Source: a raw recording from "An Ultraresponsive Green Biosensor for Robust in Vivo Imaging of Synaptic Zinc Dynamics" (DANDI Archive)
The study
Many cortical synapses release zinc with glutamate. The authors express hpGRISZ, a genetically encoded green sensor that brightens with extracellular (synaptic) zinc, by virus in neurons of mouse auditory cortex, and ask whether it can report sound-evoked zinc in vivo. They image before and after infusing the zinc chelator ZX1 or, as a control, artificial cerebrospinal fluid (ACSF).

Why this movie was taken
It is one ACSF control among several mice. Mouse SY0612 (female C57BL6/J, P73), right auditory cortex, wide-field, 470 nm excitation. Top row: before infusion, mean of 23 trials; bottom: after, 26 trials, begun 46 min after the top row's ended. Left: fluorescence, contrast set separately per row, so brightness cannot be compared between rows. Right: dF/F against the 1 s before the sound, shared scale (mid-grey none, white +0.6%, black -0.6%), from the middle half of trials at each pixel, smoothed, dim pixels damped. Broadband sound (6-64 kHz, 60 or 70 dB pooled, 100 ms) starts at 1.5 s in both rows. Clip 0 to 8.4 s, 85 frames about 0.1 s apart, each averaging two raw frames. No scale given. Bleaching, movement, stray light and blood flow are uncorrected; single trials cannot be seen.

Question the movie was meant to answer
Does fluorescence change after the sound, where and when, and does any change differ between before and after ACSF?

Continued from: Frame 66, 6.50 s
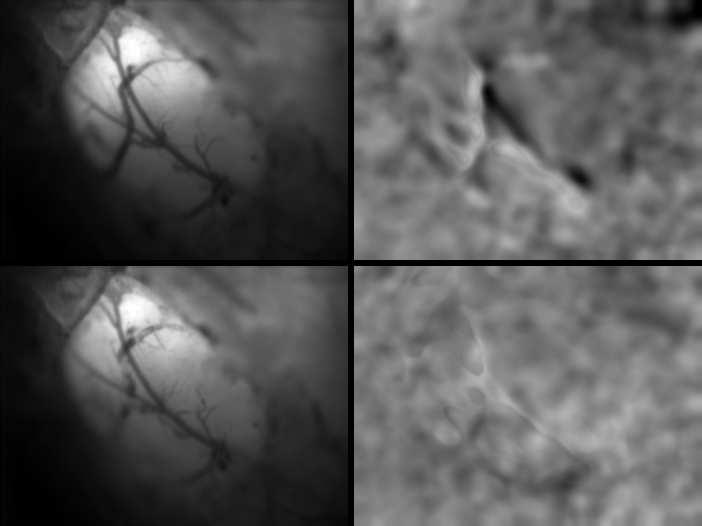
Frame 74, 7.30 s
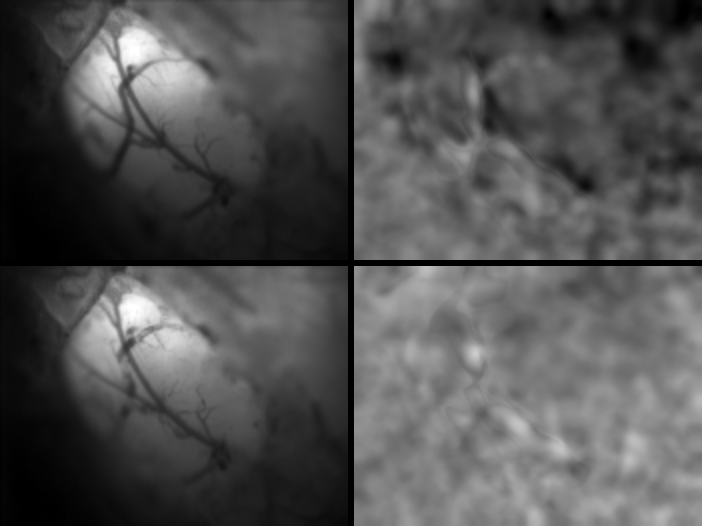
Before infusion, the brain stays displaced without a new hpGRISZ response. The dark outer flank of the oblique vessel never disappears: it weakens at 6.6 and 7.0 s, deepens at 6.8-6.9 and 7.2 s, and shrinks by 7.3 s mainly to a distal dark spot. This waxing and waning over a few tenths of a second could be residual breathing, riding on a slower shift. Because one polarity survives for so long in the typical trials, a drift shared by many of them is possible. Yet the average of all trials does not hold that polarity, so some trials must move the other way and spontaneous movement stays likely.

The partner bright band has faded by 7.3 s, while dimming spreads beyond the oblique vessel and outside the exposed cortex. The outside dimming had eased at 6.5-6.6 s and now deepens again, so slow blood-volume swings, stray light or movement fit it better than bleaching or zinc loss.

After ACSF, the vessels show mostly thin outlines until bright spots appear on the proximal and oblique vessels at 7.3 s. Their abrupt, vessel-bound onset fits movement, focus change or a blood pulse better than synaptic zinc, but one frame cannot decide.

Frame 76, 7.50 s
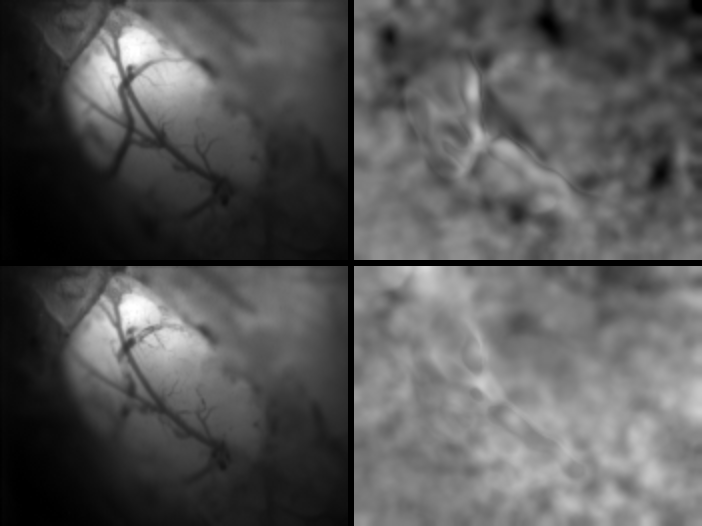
Before infusion, the vessels brighten again without a new hpGRISZ response in the surrounding tissue. A bright band re-forms along the oblique vessel by 7.4 s, and by 7.5 s the proximal vessel and the lower branch at the fork are bright too. The dark outer flank meanwhile shrinks to a thin line and a weak wedge at the fork, and the distal dark spot fades. Brightening of differently oriented vessels, with only a weak dark partner, is not simply a sideways shift; a focus change or less absorbing blood may be mixed in. The dimming outside the exposed cortex eases only slightly and stays patchy, within its usual fluctuation.

After ACSF, the bright vessel spots largely vanish by 7.4 s, so they give no evidence of zinc. By 7.5 s only thin bright edges and a short segment near the fork remain, amid patchy lightening that extends beyond the cortex.

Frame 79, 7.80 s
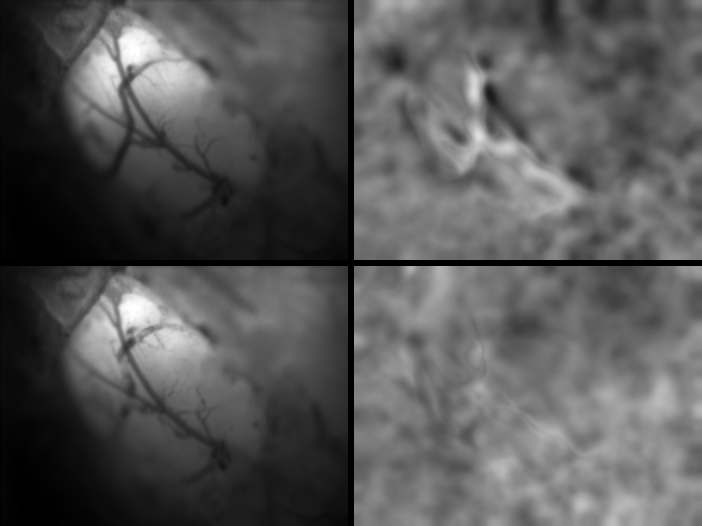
Before infusion, the brain briefly eases back and is then displaced again, without a sustained new hpGRISZ response. At 7.6 s the vessel outlines are moderate and brightening fills tissue beside the distal oblique vessel, roughly where the early response lay. It breaks up by 7.7 s, as the band along that vessel fades. Six seconds after a 100 ms sound, a patch this brief is more likely noise or movement than zinc binding and leaving the sensor.

By 7.8 s bright bands return on the proximal vessel, fork and oblique vessel, now with a strong dark wedge at the fork, a dark outer flank and a distal dark spot. This is the polarity of the earlier shifts, so I gave focus change or less absorbing blood too much weight at 7.50 s.

After ACSF, dark spots beside the vessels at 7.6 s vanish by 7.7 s, leaving thin outlines while the diffuse lightening recedes. Typical trials show little vessel displacement here, although the average of all trials still sits off its pre-sound position, and there is no focal zinc signal.

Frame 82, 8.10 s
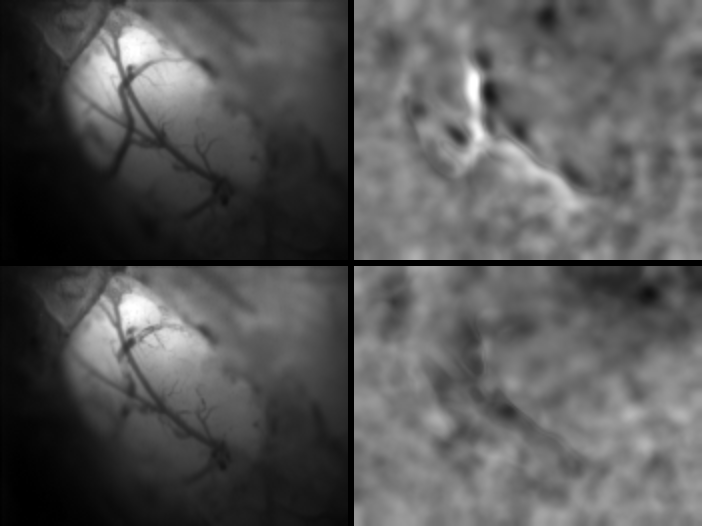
Before infusion, the brain stays displaced and by 8.1 s probably moves further, without a sustained new hpGRISZ response. The bright bands on the proximal and oblique vessels persist throughout, then strengthen sharply between 8.0 and 8.1 s, still opposite a dark outer flank and a dark wedge at the fork. Tissue below the oblique vessel lightens again at 8.0 s, near the early response site, but 0.1 s later the brightening has narrowed to the vessel. That is too brief to count as zinc accumulating and clearing.

After ACSF, the vessels lose their bright edges after 7.9 s, darken near the fork at 8.0 s, and by 8.1 s are dark from the proximal vessel into the oblique one. A faint bright outer edge on the proximal vessel suggests a small shift opposite to that before infusion, as at 6.1-6.2 s, though the weak bright partner leaves room for more absorbing blood. Dimming outside the exposed cortex builds over three frames, so stray light or movement is likelier there than zinc loss.

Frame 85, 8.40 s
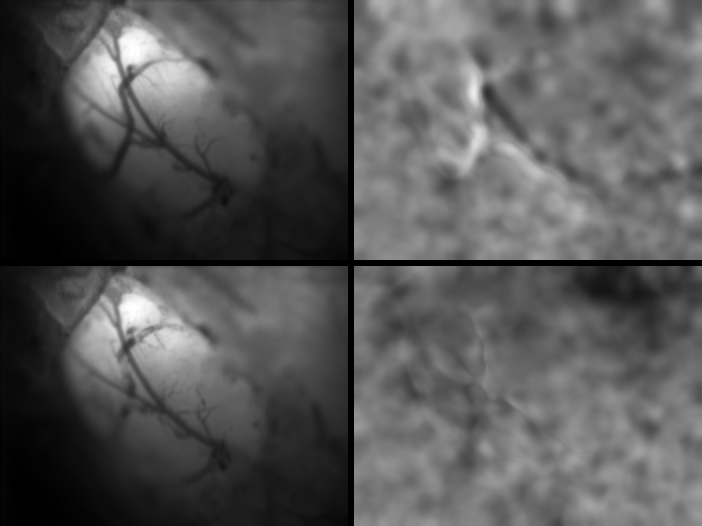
Before infusion, the brain reaches a strong displacement at 8.2 s and then partly relaxes, without a sustained new hpGRISZ response. The dark outer flank of the oblique vessel becomes continuous at 8.2 s opposite its bright band, and both weaken by 8.4 s. Brightening spreads into distal tissue at 8.3 s, near the early response site, but largely disperses within 0.1 s, too briefly to indicate zinc accumulating and clearing.

After ACSF, the vessel darkening weakens at 8.2 s and is largely gone by 8.3 s, leaving thin bright edges, so the extra absorbing blood I allowed for at 8.10 s is less likely than movement. Dimming outside the exposed cortex persists, which local zinc would not explain.

Over the whole clip, the best zinc candidate remains the pre-infusion tissue patch: a plateau of about 0.5% at 1.8-2.4 s, then a weak tail to about 4.3 s. It ran alongside a broader, opposite dimming at 1.9-3.3 s that fits a passing rise in blood volume. After ACSF both are much weaker, and the distal brightening comes later. That cannot reflect chelation; altered perfusion, excitability or movement could contribute, and this one mouse cannot separate them.

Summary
In auditory cortex, sound excites thalamic and then cortical glutamatergic terminals. Many cortical and some thalamic ones (PMC10256168) co-release zinc, which should brighten hpGRISZ on nearby neurons. Before infusion, cortex was unpatterned at rest (0-1.5 s) apart from faint vessel outlines. Tissue beside the distal oblique vessel began brightening at about 1.7 s, held about 0.5% from 1.8 to 2.4 s, halved by 2.5 s, and kept a 0.15-0.25% residue to about 4.3 s. Zinc binding and clearance could produce the early part; the tail is less secure.

A second, opposite response overlapped it: the proximal vessel and vessel-free cortex around it dimmed by 0.3-0.4% from about 1.9 s and recovered smoothly by 3.4 s, as a passing rise in blood volume would. Later, paired bright and dark vessel flanks waxed and waned to 8.4 s, mainly from brain displacement.

After ACSF, both responses were much weaker. Cortex lightened by only 0.1-0.2% at first, and distal tissue peaked near 0.4% at 2.9 s, fading by about 4.3 s amid vessel-bound signals and broad brightening.

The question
The movie answers partly. Before ACSF, fluorescence rises within about 0.2 s of sound onset, in one patch beside the distal oblique vessel (see 2.00 s). Movement is too small to explain it; flavoprotein autofluorescence is not excluded, though in other work it peaked later, near 0.6 s (PMC3714279). After ACSF, the mean over 1.8-2.4 s at this patch falls from about 0.45 to 0.14%, with a slower rise to 2.6-2.9 s. The sessions therefore differ, although ACSF contains no chelator. Another ACSF mouse of this dataset (SY0604) keeps most of its response at the same latency (0.47 to 0.36%), whereas a ZX1 mouse (SY0507) falls from 0.41 to 0.13%. This control thus fell as much as one ZX1 mouse, so a smaller response after infusion cannot by itself be credited to ZX1. Signals at 4.30, 6.50 and 8.40 s mainly follow vessels and do not show zinc.

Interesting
1. The thick branch below the fork lost about half its blood contrast between sessions, and the arching branch broke up. This branch is the vessel that darkened most after the sound before infusion, and that dimming was largely lost with it. The change is clear; clotting, compression or constriction is a guess, as is any link to the weaker response. Resting fluorescence at the patch barely changed, so sensor loss is an unlikely cause. Imaging labelled plasma or laser speckle flow before and after infusion would test perfusion.

2. Broadband sound evoked one compact patch, although several auditory fields might be expected to respond. Brightening elsewhere may have been hidden by the blood-related dimming that covered the neighbouring cortex; uneven virus expression or a locally zinc-rich field could also explain it. I am confident of the patch, unsure of its cause. A reflectance channel at a haemoglobin isosbestic wavelength, tone mapping with a calcium indicator, and ZnT3-knockout mice would separate these.

3. Before infusion, typical trials kept one direction of brain displacement for most of the time after 3.4 s, while after ACSF they moved less and often the other way. The average of all trials disagrees: it changes direction before infusion and shifts further after ACSF, so a few trials probably contain large movements. A sound-linked postural movement is possible; confidence is low. Face and body video, silent trials and single-trial registration would test it.

